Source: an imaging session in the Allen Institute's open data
# A cortex that sees the change, in a mouse that licks late or not at all

This mouse had spent 30 sessions with the same eight photographs, being trained to lick whenever one replaced another. On this day it scored no better than chance. Instead of waiting at the spout it sprinted, braked, licked and sprinted again, about every nine seconds, and it often flicked its eye sideways as it set off.

Its visual cortex nevertheless signalled most of the changes, and on average its legs reacted within about a fifth of a second. A minority of changes also drew an extra lick, usually after the deadline. The restless routine exposed a second signal in the same tissue. Cells that seemed to announce the start of a run were following eye movements, and an eye movement could make an unchanged picture look new to the circuit.

## The circuit and the experiment

The primary visual cortex (V1) is the main cortical target of the pathway from the eye through the thalamus. The lateromedial area (LM) lies beside it and exchanges dense connections with it. In both, excitatory neurons carry the output, while local inhibitory neurons regulate how much of it gets through.

Here 832 excitatory neurons, 448 in V1 and 384 in LM, were imaged together about 11 times a second in a five-month-old male. They contained the calcium indicator GCaMP6f. "Activity" means the brief calcium rises that accompany firing, which reveal bursts better than single spikes. "Upper" cells are the 524 lying about 70 and 165 µm below the surface, and "deeper" cells are the 298 at about 270 µm. Ten more V1 cells lay at 383 µm, too few to describe separately.

The mouse was head-fixed on a running wheel. For an hour a picture flashed for 0.25 s every 0.75 s, with grey in between, and repeated until another took its place. A lick 0.15 to 0.75 s after a change earned water, while a premature lick postponed the change. About 4% of flashes were left out. Five minutes of grey screen came before and after the task, and a short film, shown ten times, ended the session.

## 1. The change reaches the legs in time, but not the tongue

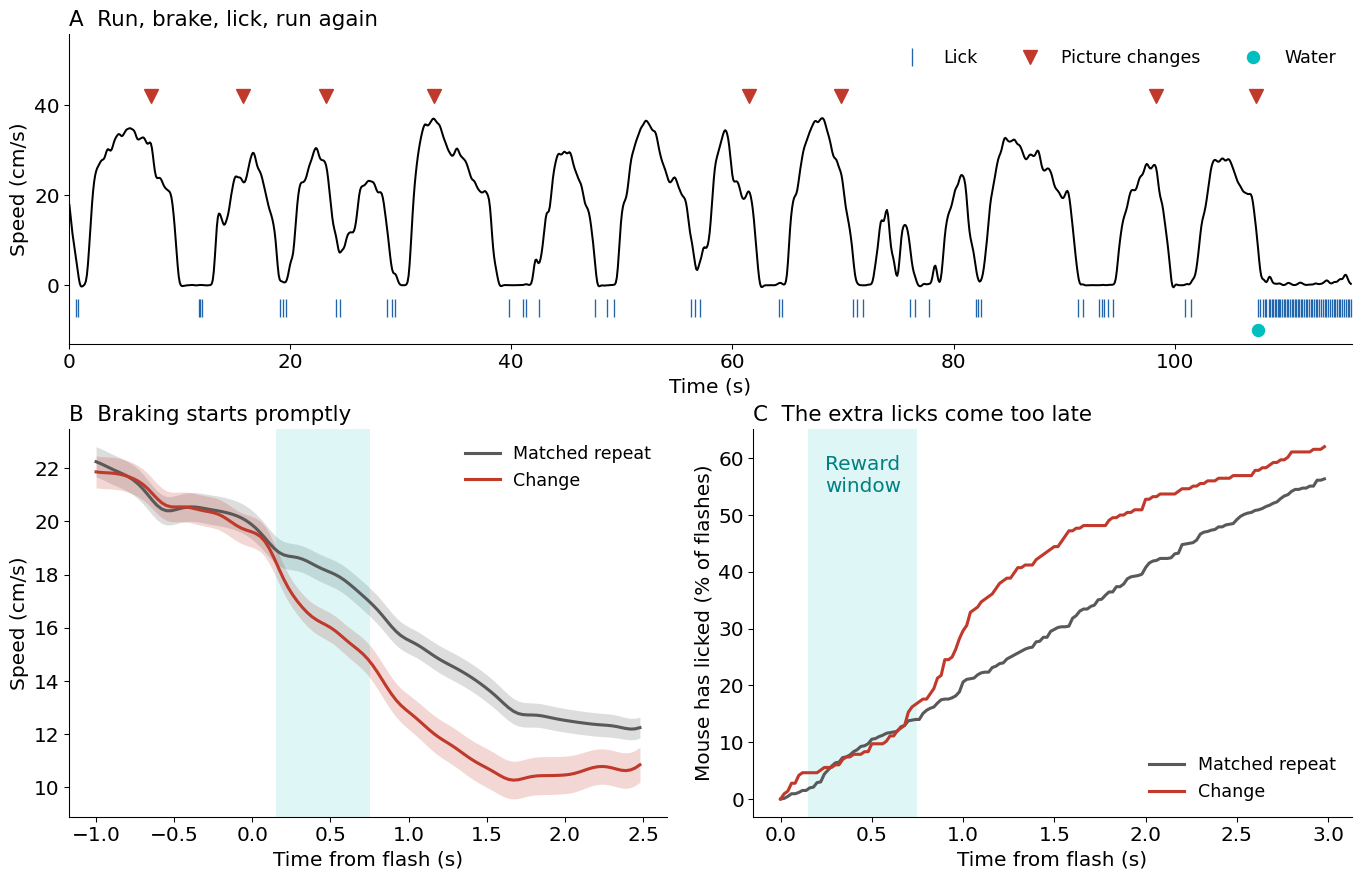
The mouse earned water on only 31 of 217 changes. Its routine (panel A) needed no pictures: on the opening grey screen, 22 of 23 stops already came with a lick. During the task, bouts of licking showed no locking to the rhythm of the flashes.

The fair comparison for a change is a repeated flash at which the mouse had the same speed and acceleration and had gone equally long without licking. A first lick fell inside the reward window after 12.5% of changes and 12.0% of these matched repeats. The rewards were therefore about what blind licking would have brought.

Yet the mouse was not blind to the change. It began to brake about 0.2 s afterwards, and by 1 s it was running 2 to 3 cm/s slower than after a repeat (panel B). Between 0.75 and 1.5 s, just after the window closed, it began licking on 27% of changes against 16% of repeats (panel C; p < 0.001). The braking was modest on average and came mostly from the first third of the task.

One likely obstacle is that this animal slowed down before it licked. It began 94% of its licking bouts below 15 cm/s, but 80% of changes found it running faster than that. Of 61 changes that arrived above 25 cm/s, none drew a lick in time, although 21% drew one within 1.5 s, against 2% of matched repeats. Because premature licks postpone the change, the task tended to deliver changes in mid-sprint, when this mouse was least able to answer.

Lateness explains only part of the failure, however. Even by 1.5 s the mouse had licked on just 44% of changes, against about 30% of repeats. And the 52 changes that found it below 15 cm/s drew a timely lick 23% of the time, no more than comparable repeats did.

## 2. Deeper cells carry the clearest change signal

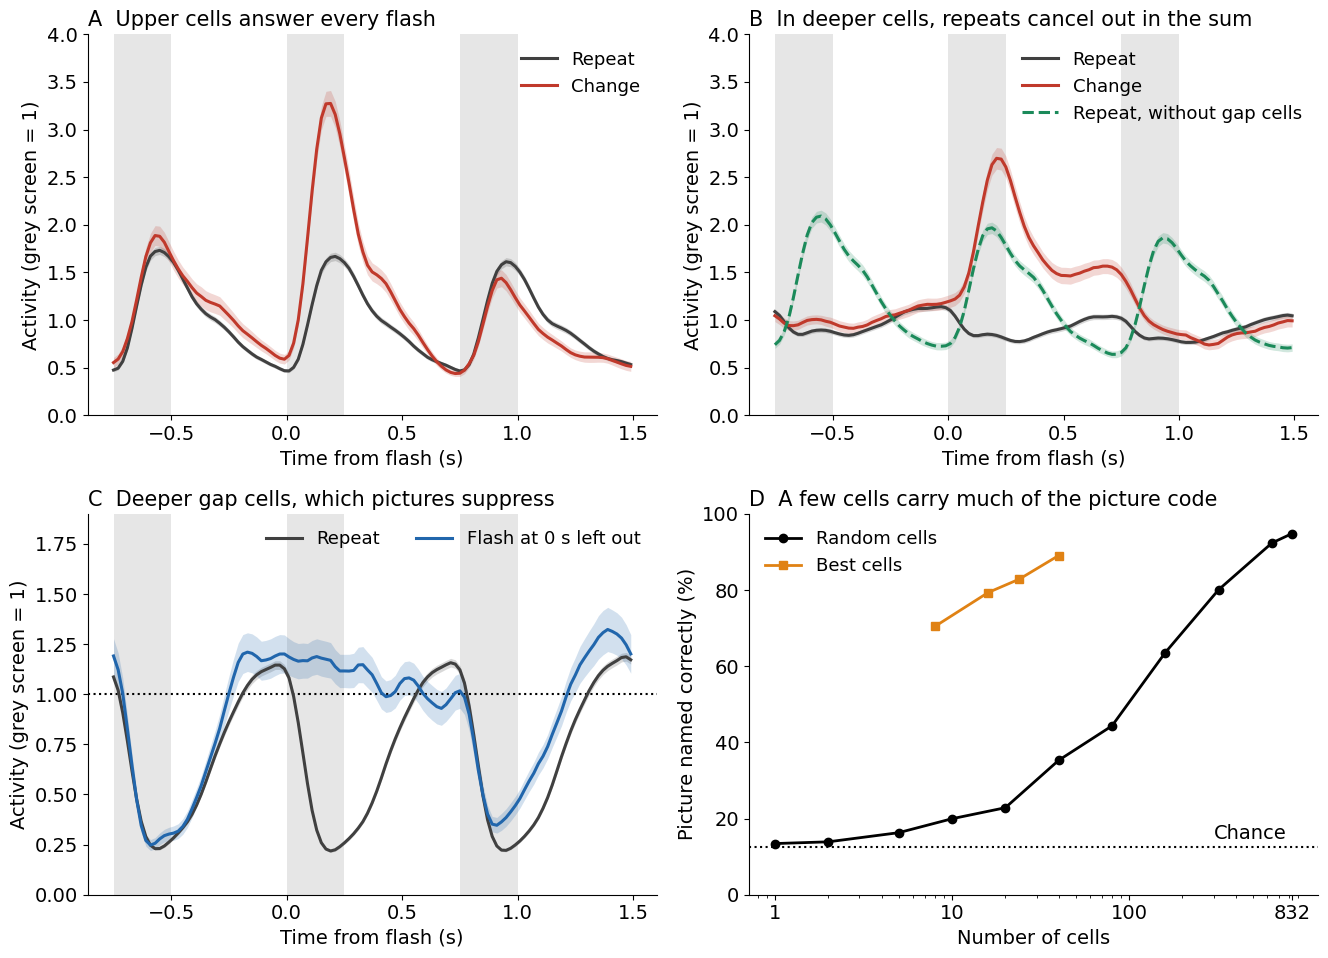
The upper cells responded to every flash (panel A; grey bars mark flashes and coloured shading shows standard errors). A repeated picture raised their activity to 2.5 times the level seen when a flash was left out, and a change raised it a further 1.7-fold.

In the deeper population (panel B), a repeat left summed activity at only 0.8 times the level without a flash, whereas a change multiplied it by 2.3. The flat response to repeats owes much to a few very busy cells that pictures suppress. With all cells weighted equally, repeats raised deeper activity 1.3-fold, not far from the upper cells' 1.5.

The preference for changes, in contrast, was widespread: 88% of deeper cells were more active at changes than at repeats, compared with 64% of upper cells. It was also brief. By the second showing of the new picture, the deeper population was back near its repeat level.

A readout of all the cells, meaning a weighted sum tested on trials it had not learned from, caught 83% of changes when allowed the mouse's own 12% rate of false alarms. Deeper LM was the best source. Fifty of its cells ranked a change above a repeat 80% of the time, where chance is 50%. Fifty deeper V1 cells reached 72%, and fifty from any upper plane reached 60 to 65%.

The signal was clearest on a set of trials that the task counted as failures. The readout caught 93% of the 59 changes followed by a late lick and 82% of the 120 followed by no prompt lick. It caught only 70% of the 37 followed by a lick before the deadline, a group that includes every rewarded trial.

This ordering needs care. Timely licks came when the mouse was already slow, and their disadvantage was no longer significant once its state was allowed for. The difference between late licks and no licks did survive allowance for speed, pupil size, picture and brain movement (correlation 0.25, p = 0.002). It was not significant, however, in the plain sum of the deeper cells or in a readout of the continuous fluorescence. The cortical signal may help to trigger the late lick, but this recording cannot show that it does.

The probable mechanism of the change signal is adaptation: inputs used by one picture weaken, so that a different picture arrives through fresh ones. Hu and colleagues (2021, PLoS Computational Biology) found that a model with depressing synapses matched neurons and behaviour in this task better than one with sustained firing. Here the last picture left a fading trace in activity. In the second half of an ordinary gap, the population still identified it 48% of the time, against a chance level of 12.5%. Late in a left-out flash that had fallen to 16%. The trace was not sustained, but it lasted long enough that it could contribute alongside adaptation.

## 3. Pictures silence cells that are busy on a blank screen

The flat response of the deeper population hides two opposing groups. About 30% of deeper cells were driven by the flashes, much as in the upper planes. Another 20% were more active in the gaps than during the pictures, compared with 9% of upper cells. Without these gap cells, the deeper population did respond to repeats, by a factor of 1.7 (dashed line in panel B).

Across all planes there were 108 gap cells, and as a group they were truly suppressed. During a flash their activity fell to 30% of its level on the long grey screen, and in the gap it recovered to 115%. Although they made up 13% of the cells, they supplied 42% of all grey-screen activity, partly because suppression is easiest to see in a busy cell. In deeper LM the dip was visible even in their uncorrected fluorescence.

When a flash was left out, the deeper gap cells simply carried on (panel C). At most two cells in the recording, both in deeper LM, became significantly more active during an omission than in the gap just before it. What might pass for a response to a missing picture was mostly the absence of the usual suppression. Electrical recordings in this task likewise found that visual cortical firing runs on through an omission without a distinct response (Nitzan and Buzsáki, 2025, Science Advances).

Local inhibition recruited by each picture is the likely cause, though no inhibitory cells were imaged. The effect is that a repeated picture changes which deeper cells are active more than it changes their total. A downstream neuron that merely added up their output would be a useful change detector.

## 4. A handful of cells carries much of each familiar picture

Overall, 38% of cells clearly distinguished among the pictures, or about half on a looser criterion, but most did so sporadically. The median selective cell gave a detectable response to just 8% of the flashes of its best picture. Only 13 cells responded to more than half. An average flash activated about 15 of the 832 cells, and a change activated about 29.

The whole population identified the picture on 94% of flashes (panel D). Eight well-chosen cells, one per picture, reached about 70%, slightly more than 160 random cells. The rest were not useless, since removing the best 40 still left 79%.

Many of the quiet cells were capable of responding. Average activity during the task equalled that on the grey screen, but the film raised it 2.3-fold, and the rise remained at matched running speeds. Of 328 cells with no detectable relation to the pictures, 187 followed the film reproducibly. Long familiarity is known to reduce the fraction of responsive excitatory cells (Garrett and colleagues, 2020, eLife), and it probably contributes here. The film also moves and contains many more scenes, so the comparison does not isolate familiarity.

## 5. The burst at the start of a run belongs to the eye

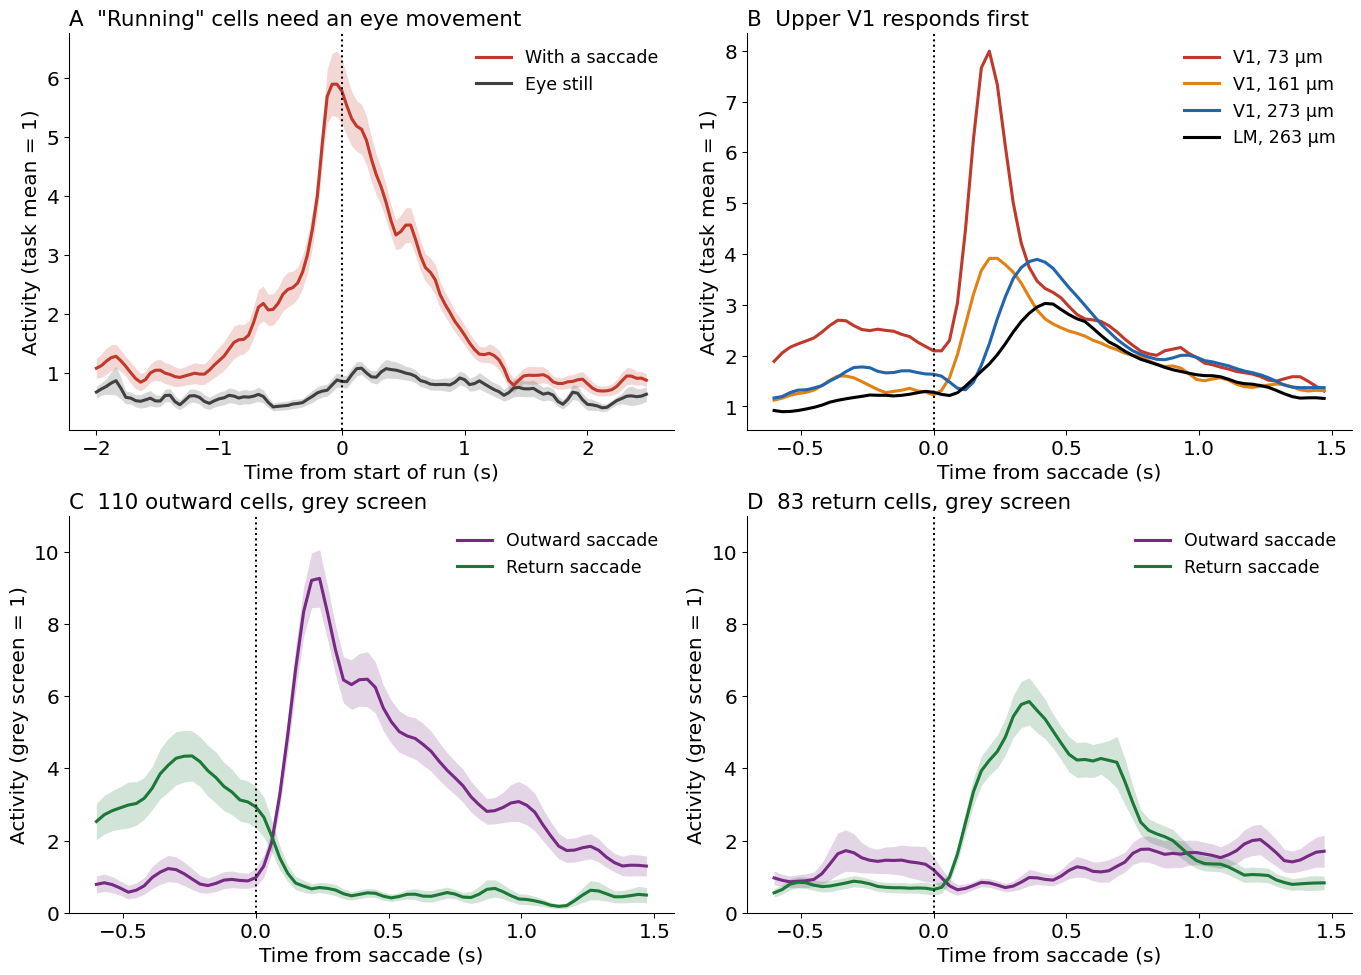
As the mouse set off, 152 cells became more active. They looked like the familiar modulation of visual cortex by locomotion, but the eye told a different story. This mouse made about nine large saccades, or rapid gaze shifts, per minute. Around the start of a run it often made an outward saccade, away from its usual gaze position, about 0.4 s before moving. A return saccade typically came about 0.3 s after it had started.

On 121 starts with a saccade, these cells reached 4.3 times their average activity. On 105 starts with the eye still, they rose only from about half their average to 0.9 times (panel A). The mouse reached the same speed, 21 cm/s, in both cases.

In all, saccades excited 341 cells, 49% of those in V1 and 31% of those in LM. That is about as many as clearly distinguished the pictures, and 148 cells did both. Of the 341, 110 preferred outward saccades and 83 preferred returns.

These preferences held on the blank grey screen (panels C and D). There, outward cells rose to 6.8 times their average after an outward saccade and fell to 0.6 after a return. Return cells gave 4.5 for their own direction and 0.9 for the other. The raised activity before returns in panel C is probably left over from the preceding outward movement. A readout that learned saccade direction during the task was 97% correct on the grey screen, and over the whole session 80 random cells gave about 81%. The responses also persisted during steady running, and two intermingled groups with opposite preferences are hard to explain by arousal alone.

Within V1, the response peaked later with depth (panel B). The median cell peaked 0.24 s after the saccade in the shallowest plane, 0.30 s at 161 µm and 0.38 s at 273 µm. Deeper LM peaked at 0.42 s. Upper V1 kept its lead on the grey screen. It also led, by up to 0.08 s, after a picture change, so these calcium peaks do not by themselves reveal where the signal enters.

Miura and Scanziani (2022, Nature) showed that mouse V1 receives a non-visual signal of saccade direction from the pulvinar, a higher-order part of the thalamus. It enters through the superficial layers and survives silencing of the retina. That pathway would explain the direction preference and is compatible with the order seen here. Their responses began before the eye moved, however, whereas the calcium responses here followed it. The edges of a grey monitor also sweep across the retina, so a visual contribution remains possible.

## 6. A gaze shift makes an old picture look new

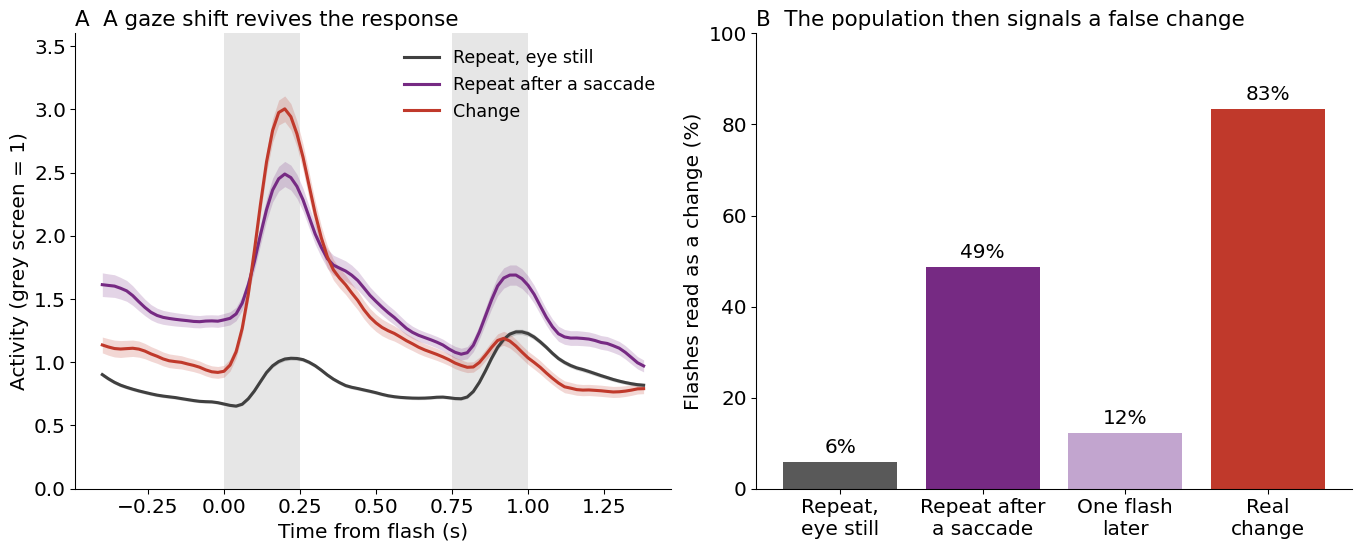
If the circuit remembers the last picture through adapted inputs, moving the eye should partly defeat that memory, because the same picture then lands on different receptors. On 242 occasions the mouse shifted its gaze in the grey gap between two identical flashes.

The next flash evoked a response approaching that of a real change (panel A). The change readout was fooled by 49% of these flashes, compared with 6% of repeats seen with a still eye. One flash later the rate had fallen to 12% (panel B). The effect was just as large when the mouse was running throughout.

Some of this was the lingering saccade response, which raised activity before the flash arrived. But saccades on the long grey screen, with no picture to follow, fooled the readout only 15% of the time. The picture-specific part of the summed response, each cell's answer to its best picture minus its answer to the others, also grew 1.5-fold, compared with 2.2-fold at a real change. It grew most in the saccade-excited cells, although false changes still rose from 10% to 30% without them.

The change signal in V1 and LM therefore does not fully discount the animal's own eye movements. The simplest reading is that it reports novelty on the retina, though a brief rise in visual gain after each saccade could produce a similar result. One guess is that later areas use the saccade signal, present in the same population, to dismiss these false alarms. Whether the mouse itself was fooled is unknown.

## 7. Three unusual cells in LM

One cell, 71 µm deep, was an almost perfect detector of a single photograph. It responded to 491 of that picture's 519 flashes and to only 37 of the 4,104 other flashes. Its second response after a change was as large as its first. Such a cell keeps reporting what is on the screen after much of the population has adapted, presumably because its input lies far above threshold.

A deeper cell acted as a speedometer that pictures switched off. It was nearly silent at rest and grew steadily more active with speed, on the grey screen as well as in the task. Alone it accounted for 22% of the variation in running speed, as much as 80 random cells; the whole population accounted for 58%. Yet during each flash its activity fell to about 5% of its level in the gaps. Some cells therefore do follow locomotion, and this one probably combines a running-related drive with strong visual inhibition.

Another deeper cell became active 1.5 to 5 s after 30 of the session's 36 water deliveries, five of which were free. It reached 11 times its average activity and then faded while the licking went on. It was also active in 21 of 72 long unrewarded stops, so it may follow swallowing, posture or a fall in arousal rather than reward itself. All three cells were picked out from hundreds and show what is possible, not what is typical.

## What one session can say

These results come from one mouse on one day, and each depth in each area is a single field of view. Depth is only a rough guide to cortical layer, and the mechanisms are inferences from timing and from other work.

Within those limits, V1 and LM held a good record of which picture was present and whether it had just changed, even while the animal's score was at chance. Much of the failure probably lay later, in turning that signal into a lick. And the change signal had a weakness of its own: it rose when the picture changed, but often also when only the eye had moved.

